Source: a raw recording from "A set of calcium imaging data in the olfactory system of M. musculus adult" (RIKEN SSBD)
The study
In vivo two-photon GCaMP imaging of the adult mouse olfactory system, from sensory neurons to mitral/tufted cells, comparing activity during nasal airflow (natural breathing, artificial sniffing or continuous flow) and during odors at several dilutions.

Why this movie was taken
It is one of a series pairing benzaldehyde or valeraldehyde (1:100) with periodic or continuous airflow; at least two trials share this description. Here the labels imply benzaldehyde 1:100 with continuous airflow, though the odor itself may be pulsed. The signal is from mitral/tufted cells in the olfactory bulb, inferred to be dendrites in glomeruli; GCaMP variant not recorded. Both panels show the same 509 x 24 µm strip, 0.66 µm per pixel, enlarged 3x. Top: gray fluorescence. Bottom: dF/F against the mean of 47-52 s, 4 µm blur: black no change, red to yellow to white increase (+30, +80, +150% or more), blue to cyan decrease (-25, -50%). Frames are 0.106 s apart, each the mean of 3 scans, covering 47.0-68.8 s of a 76 s recording. Odor onset, about 54 s, is inferred from other sampled trials, not recorded. Motion and bleaching are uncorrected and detector offset is not subtracted, so slow drifts or focus shifts can mimic dF/F changes, especially in dim areas.

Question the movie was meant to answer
Does mitral/tufted fluorescence change around the odor period under continuous airflow, and if so where, when and in which direction?

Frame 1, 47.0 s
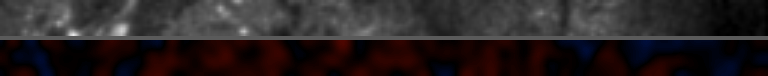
The mitral and tufted cells are at rest here, before the presumed odor onset, and their calcium sits close to its baseline level. These are the output neurons of the olfactory bulb. Each normally sends one apical dendrite into a single glomerulus, where its tuft receives glutamate from sensory axons that all express the same odorant receptor. Spikes and synaptic input let calcium into the tuft, and GCaMP brightens. Periglomerular and granule cells hold the output back through inhibition, so an odor can raise or lower a glomerulus's signal. Sensory neurons also respond to the mechanical force of airflow, and breathing normally delivers odor in pulses. Continuous flow removes that rhythm, so the trial asks how benzaldehyde is represented without it.

The strip crosses several rounded, finely textured patches separated by darker gaps, probably glomerular neuropil filled with dendritic tufts. The few brighter spots may be cell bodies or thick dendrites with more indicator or higher resting calcium. dF/F shows only faint, patchy increases through the middle and slight decreases, mainly toward the dim end, with no glomerulus clearly active. Because this frame falls inside the baseline window, these small deviations probably reflect noise, slight motion or ongoing activity.

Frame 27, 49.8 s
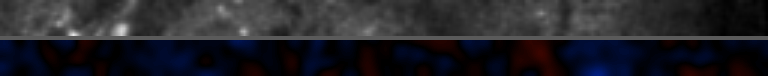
The mitral and tufted cells stay at rest, and no glomerulus shows a calcium change that outlasts the fluctuations. The faint rise through the middle patches at 47.0 s is gone by about 48 s. The same neuropil then dips slightly below the mean, and by 49.8 s small rises and dips are scattered along the strip, changing sign within about half a second. The bright spots and patch borders hold their positions to within about 0.2 µm, so no sideways tissue shift is hiding a response.

A tuft driven by its receptor-matched axons would be expected to brighten as a whole. These changes are only about 2-5%, yet the two halves of a patch tend to rise and dip together, while the bright-spot end varies by less than 1%. That favors weak spontaneous activity, shared within a glomerulus, over photon noise or movement. The early fading could still include slight bleaching or focus drift. Any steady mechanical drive from the airflow would be hidden in this baseline, so dF/F cannot show whether it exists.

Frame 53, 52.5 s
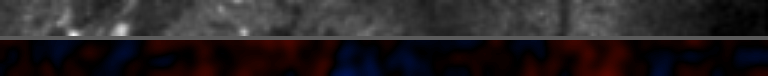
The mitral and tufted cells are still at rest before the presumed odor onset, and their glomeruli flicker one by one. Near 51.1 s, the patch just beyond the narrow dark gap toward the dim end rises by about 9%, almost as a whole, while the neuropil on the near side of the gap dips by about 5-8%. By 51.6 s that rise has gone and the neighbor has turned slightly positive.

Tufts in one glomerulus share sensory input and are electrically coupled in other work, so a brief spontaneous burst could lift them together. The rise is shallow and gone within half a second, but slight motion is a poor explanation: the bright spots and the gap stay put, and the two sides of the gap move in opposite directions. At 52.5 s, weak rises span a patch near the brighter end and the one beyond the gap, too close to the preceding flicker to count as a response.

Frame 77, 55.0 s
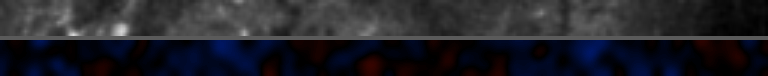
The mitral and tufted cells show no sustained odor response in the first second after the presumed onset. At 54.2 s the patch holding the small isolated bright spot rises by about 7% across most of its neuropil, while parts of the next two patches toward the dim end dip. That is no larger than the flicker seen beyond the gap near 51.1 s. By 54.6 s the same patch is about 5% below baseline, and it stays slightly low at 55.0 s.

The timing and patch-like shape could suit a brief shared burst of spontaneous input to one glomerulus, perhaps cut short by inhibition. The bright spots do not move, so a sideways shift does not explain it.

The shallow dips now outnumber the rises along the strip. Inhibition is possible, but similar widespread dips at 53.8 s, before the presumed onset, make slow drift or ordinary flicker at least as likely. Odor may also not yet have reached the epithelium, since the onset time is inferred.

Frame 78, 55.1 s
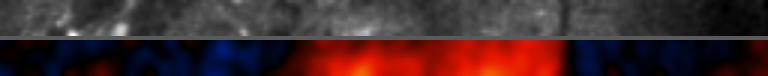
The mitral and tufted cells now respond strongly: within one 0.1 s step, calcium rises across a continuous stretch of neuropil, probably two or more neighboring glomeruli. The increase averages about 25%, reaching 40% in places, far above the earlier flicker, and peaks in two places. It stops sharply at the narrow dark gap, and the patch beyond stays near or slightly below baseline. The resting bright spots toward the other end barely change, so a tissue shift or focus jump is now unlikely.

The tufts are probably being driven by a synchronous volley from sensory axons whose receptors bind benzaldehyde, with local excitation recruiting the whole tuft. The sharp border fits glomeruli with different receptor inputs. Arrival about 1 s after the inferred onset supports the earlier suggestion that odor had not yet reached the epithelium, though the true onset is unknown. The shallow dips on either side match the earlier flicker, so they don't yet show lateral inhibition.

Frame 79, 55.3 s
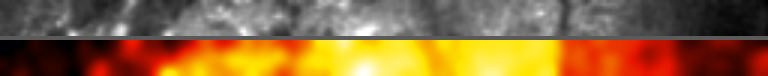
The mitral and tufted cells are now in a much larger, wider response, with glomeruli joining at different times. In the stretch that fired first, calcium climbs in one 0.1 s step from about 25% above baseline to roughly 90-100%, higher at the same two foci. The neighboring patch toward the bright-spot end, flat or slightly low at 55.1 s, now rises by about 60%, its fine processes brightening while the dark gap beside it stays dark.

The patch beyond the narrow gap also rises, by about 40%, with a sharp step at the border. It was late at 55.1 s rather than unresponsive, and the dips around the first response have reversed.

The staggered start probably reflects odor building up in the mucus, driving the most sensitive receptors first; slower local excitation or brief early inhibition could also contribute. The dim end has risen by only about 20%, so it lags even the patch beside it; with so little change, out-of-focus light from active neighbors cannot yet be excluded.

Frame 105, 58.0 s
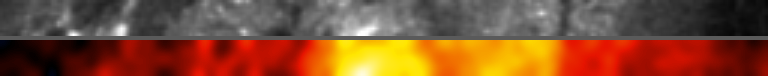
The mitral and tufted cells now fire in a regular train, and each glomerulus answers it differently. The two central foci peak at about 55.4, 56.0, 56.6, 57.2 and 57.8 s, averaging roughly 125-130% and 105-115%, and fall to about 30-40% between peaks. The patch beyond the narrow gap follows at about 80-90% and empties more fully. The neighbor toward the bright-spot end is phasic: in the first volley it matches or exceeds the foci, reaching about 130% at 55.4-55.5 s, but it nears baseline by 56.3 s. After that it gives only rises of about 20%, peaking 0.1-0.2 s after the foci. Receptor adaptation or periglomerular inhibition could weaken and delay it.

The spacing is steady at 0.60 s, the period of the artificial sniffs in this series' periodic-airflow trials, and no such rhythm was visible before odor. Pulsed odor delivery is therefore likelier than residual breathing or bulbar feedback.

The dim end rises to about 75% by 55.5 s and holds that while its neighbors fall and rise again. Its outer edge is sharp, so it is probably a separate, slower glomerulus rather than stray light.

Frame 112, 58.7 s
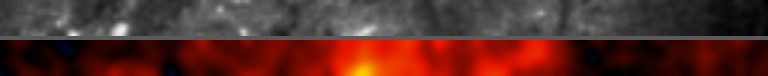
The mitral and tufted cells fire another strong, shared burst, lasting about half a second. After falling to roughly 30-50% by 58.1 s, the central foci climb together to about 130% and 110% at 58.4 s, then sink to about 35% and 25% by 58.7 s. The patch beyond the narrow gap keeps the same timing at lower amplitude, reaching about 70% and returning to baseline.

This synchrony across a glomerular border suggests a common rhythmic drive. The burst comes 0.6 s after the last, again on the artificial-sniff period of the series, so odor pulses remain likelier than separate local oscillations; bulbar feedback could shape each burst. Breathing isn't recorded here.

The neighbor toward the bright-spot end is nearly silent, about 5%, while the foci climb, then reaches about 20% at 58.5-58.6 s as they fall. That is several times its resting flicker, so it is probably driven weakly and late, by less sensitive or adapted receptors or after early inhibition.

The central signal takes roughly 0.2 s to fall halfway after its peak, and the bright spots stay in place, so a focus shift is not needed to explain the decay.

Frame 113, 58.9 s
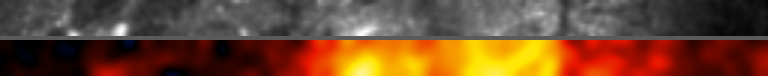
The mitral and tufted cells enter another shared burst, about half a second after the 58.4 s peak. Within one 0.1 s step, the central focus beside the narrow gap climbs from about 25% to 70%, overtaking the other focus, which had decayed less and goes from about 35% to 65%. The patch beyond the gap goes from baseline to about 30%, still with a sharp step at the border, and the dim end rises weakly.

The repeat strengthens the case for a common drive, probably odor pulses reaching several glomeruli at once, each scaled by its receptors' sensitivity. This upstroke keeps the 0.6 s spacing held since the first volley, too regular to suggest free breathing. The focus beside the gap has been ahead at nearly every upstroke, so its axons are probably recruited slightly sooner.

The neighbor toward the bright-spot end stays at about 7% here, which supports adaptation or inhibition specific to that glomerulus. The bright spots keep their place, so the swing is unlikely to be motion.

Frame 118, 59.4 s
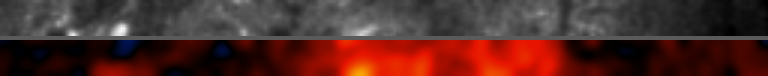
The mitral and tufted cells complete another shared burst, peaking about 0.6 s after the last. The central foci reach about 125% and 110% on average at 59.0-59.1 s, more at their hottest points, and the patch beyond the narrow gap peaks with them at roughly 65%. That patch is back near baseline by 59.4 s, while the foci still hold about 30%. The focus farther from the gap fades slowest, perhaps because its sensory input is stronger or lasts longer.

The neighbor toward the bright-spot end rises late. It reaches roughly 20% across much of its neuropil at 59.2 s, when the others are already falling, then fades, as it did in the previous bursts. Less sensitive receptors, partial adaptation or early inhibition could each delay it. The repeated phase lag is hard to explain by one focus shift affecting the whole strip.

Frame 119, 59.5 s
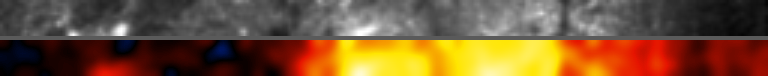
The mitral and tufted cells fire again, and most of this upstroke fits into one 0.1 s step. The central foci jump together from about 30% above baseline to roughly 85-90%, the focus beside the narrow gap slightly ahead; the patch beyond the gap goes from near baseline to about 45%, and the dim end rises weakly. So steep a joint rise suggests a synchronous sensory volley that recruits tufts in several glomeruli, with each response scaled by its own input. It is on time for the 0.6 s train, about 1.65 Hz, which fits pulsed odor better than breathing, although neither was recorded.

The neighbor toward the bright-spot end stays near baseline, as it did early in the last bursts, which fits its late, weak drive. The small rise near the bright spots barely changes, so it does not follow this burst closely. Bright structures stay in place as the signal jumps, so motion is an unlikely cause.

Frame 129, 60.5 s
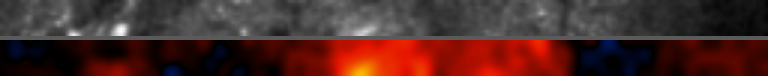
The mitral and tufted cells go through two more shared bursts, peaking near 59.6-59.7 and 60.2 s. At each peak the central foci average roughly 120-125% and 110%, and the patch beyond the narrow gap reaches about 60-70%. The recent peaks lie 0.6 s apart, so the drive holds at about 1.65 Hz, probably pulsed sensory input.

The foci fall only to about 20-40% between bursts, which suggests calcium left over from the last burst or a sustained input beneath the rhythm. The patch beyond the gap empties almost fully each time and touches baseline, slightly below in places, at 60.5 s. Its peaks have also shrunk from nearly 90% early on, which fits partial adaptation of its sensory input; the central foci have lost far less.

The neighbor toward the bright-spot end again lags, holding about 20% at 59.8 s as the foci fall, and rising to about 15% at 60.3 s. This supports late drive, perhaps weakened by adaptation or inhibition.

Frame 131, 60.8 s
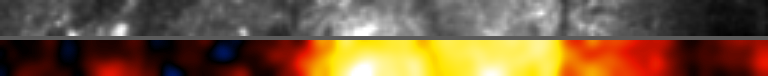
The mitral and tufted cells begin another shared burst on schedule, so the 0.6 s drive continues. The rise takes at least two 0.1 s steps. The central focus beside the narrow gap moves first, from about 20% above baseline to 65%, and briefly overtakes the other focus; then both reach roughly 105%. The same order has shown on nearly every upstroke, so its axons are probably recruited slightly earlier in each volley, although the lead is only a few hundredths of a second, less than one frame.

The patch beyond the gap swings from baseline to about 20%, then 45%. Any inhibition behind its deep trough was therefore too weak or brief to block the next volley, although its peaks have been shrinking.

The central foci still respond at nearly full strength more than 5 s after the first response, so their input shows little net adaptation. The neighbor toward the bright-spot end stays near baseline, with only flicker-sized dips; whether it again rises late cannot be judged yet.

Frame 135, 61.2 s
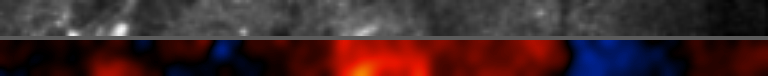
The mitral and tufted cells finish this burst and fall into their deepest trough of the recent series. Both central foci peak near 60.9 s, 0.6 s after the last peak, so the train has kept its period through ten volleys. By 61.2 s the focus beside the narrow gap has dropped to roughly 10-20%, while the farther one holds about 20-40%, again fading slowest. The lower floor suggests that less calcium or sustained input is left between volleys.

The patch beyond the gap goes from about 50-55% to roughly 10% below baseline across most of its neuropil, stopping at the gap. Its troughs have been deepening, so periglomerular inhibition after each volley or a loss of sensory drive becomes more plausible. Either would have to remove activity already present before odor, perhaps airflow-driven. The bright spots and the gap stay in place, so motion is not needed to explain it.

The neighbor toward the bright-spot end rises weakly, to almost 20% at 61.0 s as the foci fall, so its lag recurs.

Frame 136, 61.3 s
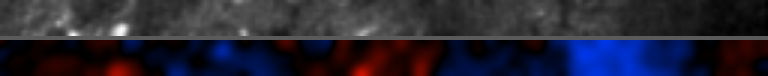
The mitral and tufted cells now fall almost back to rest, the emptiest trough since the odor response began. In one 0.1 s step the slow-fading focus drops from about 27% to 7%, a little higher at its brightest point. The focus beside the narrow gap slips slightly below baseline. A bright process in the slow focus dims without moving, so sideways motion doesn't explain the loss.

The patch beyond the gap deepens to about 20% below baseline, still ending sharply at the gap. That now exceeds the usual flicker and makes real suppression likelier, by periglomerular inhibition or loss of ongoing sensory drive. In other work, suppressed mitral/tufted calcium nearly always came with reduced glutamate input to the same glomerulus [PMC8059884], which favors lost drive. The neighbor toward the bright-spot end also dips, but only slightly.

With so little calcium left, any sustained input beneath the rhythm has weakened or been suppressed. On the 0.6 s schedule the next upstroke should already be visible, and it isn't, so the odor pulses have probably stopped.

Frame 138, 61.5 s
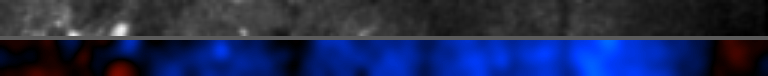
The mitral and tufted cells drop below their pre-odor calcium level in nearly every glomerulus that had responded, so the undershoot is no longer confined to the patch beyond the narrow gap. That patch reaches about 25-30% below baseline. The focus beside the gap is clearly low by 61.4 s, and by 61.5 s both foci sit roughly 15-20% low. The slow-fading focus crosses last, and the neighbor toward the bright-spot end falls by about 10-20%.

If the undershoot is real, these tufts held some calcium before odor, perhaps from airflow-driven or spontaneous input, which has now been withdrawn or suppressed. Periglomerular inhibition built up by the bursts could do this, as could a pause in sensory drive. Its spread makes inhibition special to the far patch less likely.

The staggered order and the unchanged bright-spot end argue against simple bleaching or one uniform focus shift, and a second benzaldehyde trial on the same glomeruli undershoots in the same way. The next volley should be peaking now but is absent.

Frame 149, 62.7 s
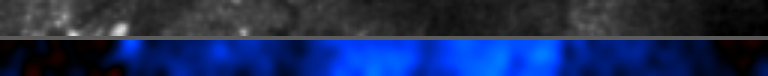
The mitral and tufted cells have stopped bursting, and their glomeruli now leave the undershoot on separate time courses. The last peak was at 60.9 s, so at the 0.6 s pace three volleys have failed to appear. The odor pulses have probably ended.

Both central foci sink further, to roughly 25-35% below baseline by about 62.2 s, and stay there. A shallower seam between them suggests two glomeruli. The patch beyond the narrow gap, first to dip, recovers from about 28% to 12% below baseline, its fine texture reappearing. The bright-spot neighbor stays shallow.

The foci have the longest undershoot, but the far patch was just as deep, so depth does not simply follow response size. Inhibition, afterhyperpolarization or depressed axon terminals could each withdraw pre-odor activity. In periodic-airflow trials of this series, the same tissue follows each air pulse before odor but almost stops for about a second afterward, so airflow-driven activity can be lost, unless the flow itself paused. Opposite trends across one sharp border make bleaching or a uniform focus shift poor explanations.

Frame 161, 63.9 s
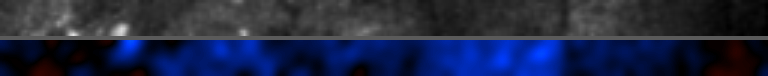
The mitral and tufted cells stay without bursts, about 3 s after the last peak, and the two central foci now recover separately. The slow-fading focus climbs over roughly 1 s from about 25-30% below baseline to only 5-10% below. Its bright process reappears and reaches baseline by 63.7-63.9 s. The focus beside the narrow gap stays about 20-30% low until 63.7 s, easing only slightly by 63.9 s, so the seam between them looks more like a border between two glomeruli.

The smooth climb has none of the steepness of the volleys. It probably reflects fading inhibition or afterhyperpolarization, or gradual return of tonic sensory input, perhaps airflow-driven. Both foci responded almost equally, so response size alone does not set how long an undershoot lasts; local inhibition or axon-terminal recovery may differ. A second benzaldehyde trial shows the same order of recovery, and valeraldehyde with periodic airflow drives one focus far more than the other, which supports two separately wired glomeruli.

The other patches remain shallowly low with little change. Bleaching cannot produce the recovery.

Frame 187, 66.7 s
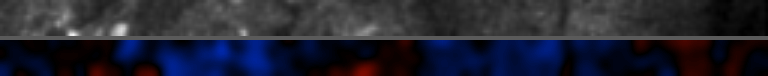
The mitral and tufted cells remain free of bursts almost 6 s after the last peak, and their glomeruli continue an uneven return toward rest. The slow-fading focus is back around baseline, its bright process rising briefly by about 15% at 65.3 s and again at 66.7 s. The focus beside the narrow gap eases from about 18% to 10% below baseline by 65.5 s, slips back to about 15% below at 66.2 s, and is about 7% low at 66.7 s.

Both foci tend to rise and dip together, while the patch across the gap does so much less. The shared swings could be weak spontaneous or airflow-linked input returning. They last about a second or more and lack the 0.6 s rhythm of the odor volleys.

The patch beyond the gap ends close to baseline. The bright-spot neighbor stays about 7-10% low but has recovered slightly, which lasting inhibition fits better than bleaching. The dim end drifts a few percent above baseline, too little, over too dark a background, to count as activity yet.

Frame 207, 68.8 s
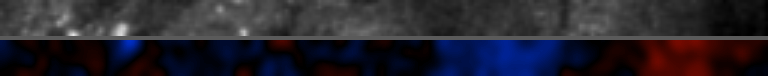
The mitral and tufted cells stay free of bursts to the end of the movie, nearly 8 s after the last peak, but recovery remains uneven. The focus beside the narrow gap is still the laggard: it sinks to about 15-17% below baseline at 67.6-67.7 s, rises to about 5% below by 68.3 s, and ends about 10% low. The slow-fading focus dips with it and returns to baseline. Lasting inhibition or slow recovery of axon terminals could hold one glomerulus down, though local focus drift remains possible.

The neighbor toward the bright-spot end rises to nearly baseline by 68.8 s, so bleaching does not account for its deficit.

The dim end holds a rise of about 10%, too persistent to dismiss as flicker. It also appears late in a second benzaldehyde trial, so weak tonic activity is possible, but focus drift over dark tissue is not excluded.

Overall, the odor period brought glomerulus-specific excitation in ten regular volleys despite continuous airflow, then an undershoot. Their 0.6 s spacing matches the series' artificial sniffs, so pulsed odor delivery is the likeliest pacemaker, although it was not recorded.

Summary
Mitral and tufted cells receive input in glomeruli from sensory axons sharing one receptor, and local inhibitory cells shape their output. Their tufts flickered weakly, glomerulus by glomerulus, until 55.0 s. At 55.1 s calcium rose abruptly in the central neuropil, probably two glomeruli, and by 55.3 s both neighboring patches had joined. Ten volleys followed, 0.60 s apart, from 55.4 to 60.9 s. The central foci averaged about 105-130% at every peak. The patch beyond the narrow gap followed, shrinking from nearly 90% to about 55%. The neighbor toward the bright-spot end matched or exceeded the foci in the first volley, at about 130%, then managed only about 20%, 0.1-0.2 s late. The dim end rose slowly to about 75% and declined. From 61.2 s the patch beyond the gap fell below baseline, and by 61.5 s the other responders had too, reaching about 25-30% low in the strongest. Recovery was uneven: the slow-fading focus was near baseline by about 65 s, while the focus beside the gap was still about 10% low at 68.8 s. Shared sensory drive scaled by receptor sensitivity, followed by inhibition or loss of tonic input, would explain this, but neither was measured.

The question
The movie answers most of it. Fluorescence clearly changes around the presumed odor period: excitation begins at 55.1 s, is broad at 55.3 s, recurs every 0.6 s, and last peaks at 60.9 s. It is sustained in the central foci, partly adapting beyond the gap, and largely transient in the bright-spot neighbor; the bright-spot end itself changes little. Decreases follow from 61.2 s. Excitation is convincing because it is large, has sharp borders, comes without matching tissue movement, and repeats in a second benzaldehyde trial. The early suppression also repeats there; small late offsets are less certain, since drift could contribute. Without recorded odor timing or an odor-free trial, benzaldehyde is the probable cause, not a proven one.

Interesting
1. Glomeruli burst together at about 1.65 Hz throughout the response, despite continuous airflow. The period equals the artificial sniff of the series' periodic trials, and no such rhythm precedes the odor here. Pulsed odor is therefore likelier than residual breathing or bulbar feedback. I am confident of the rhythm and fairly confident that it is imposed from outside. Record odor concentration and respiration, and image sensory axon terminals.

2. The bright-spot neighbor is among the strongest responders in the first volley, then weak and late in all that follow; the second trial repeats this. Receptor adaptation or periglomerular inhibition could convert a strong response into a weak, late one. I am confident of the pattern, not its cause. Image terminals and tufts together, vary concentration, and block GABA receptors locally.

3. The undershoot starts beyond the gap and lasts longest in the focus beside it, although the two central foci responded almost equally. Other work found that suppressed mitral/tufted calcium usually came with reduced glutamate input [PMC8059884], so lost sensory drive is a strong candidate; inhibition or afterhyperpolarization could add. I am confident of the early undershoot, less so of the late one. Image glutamate and calcium together, and compare airflow-driven activity before and after odor.

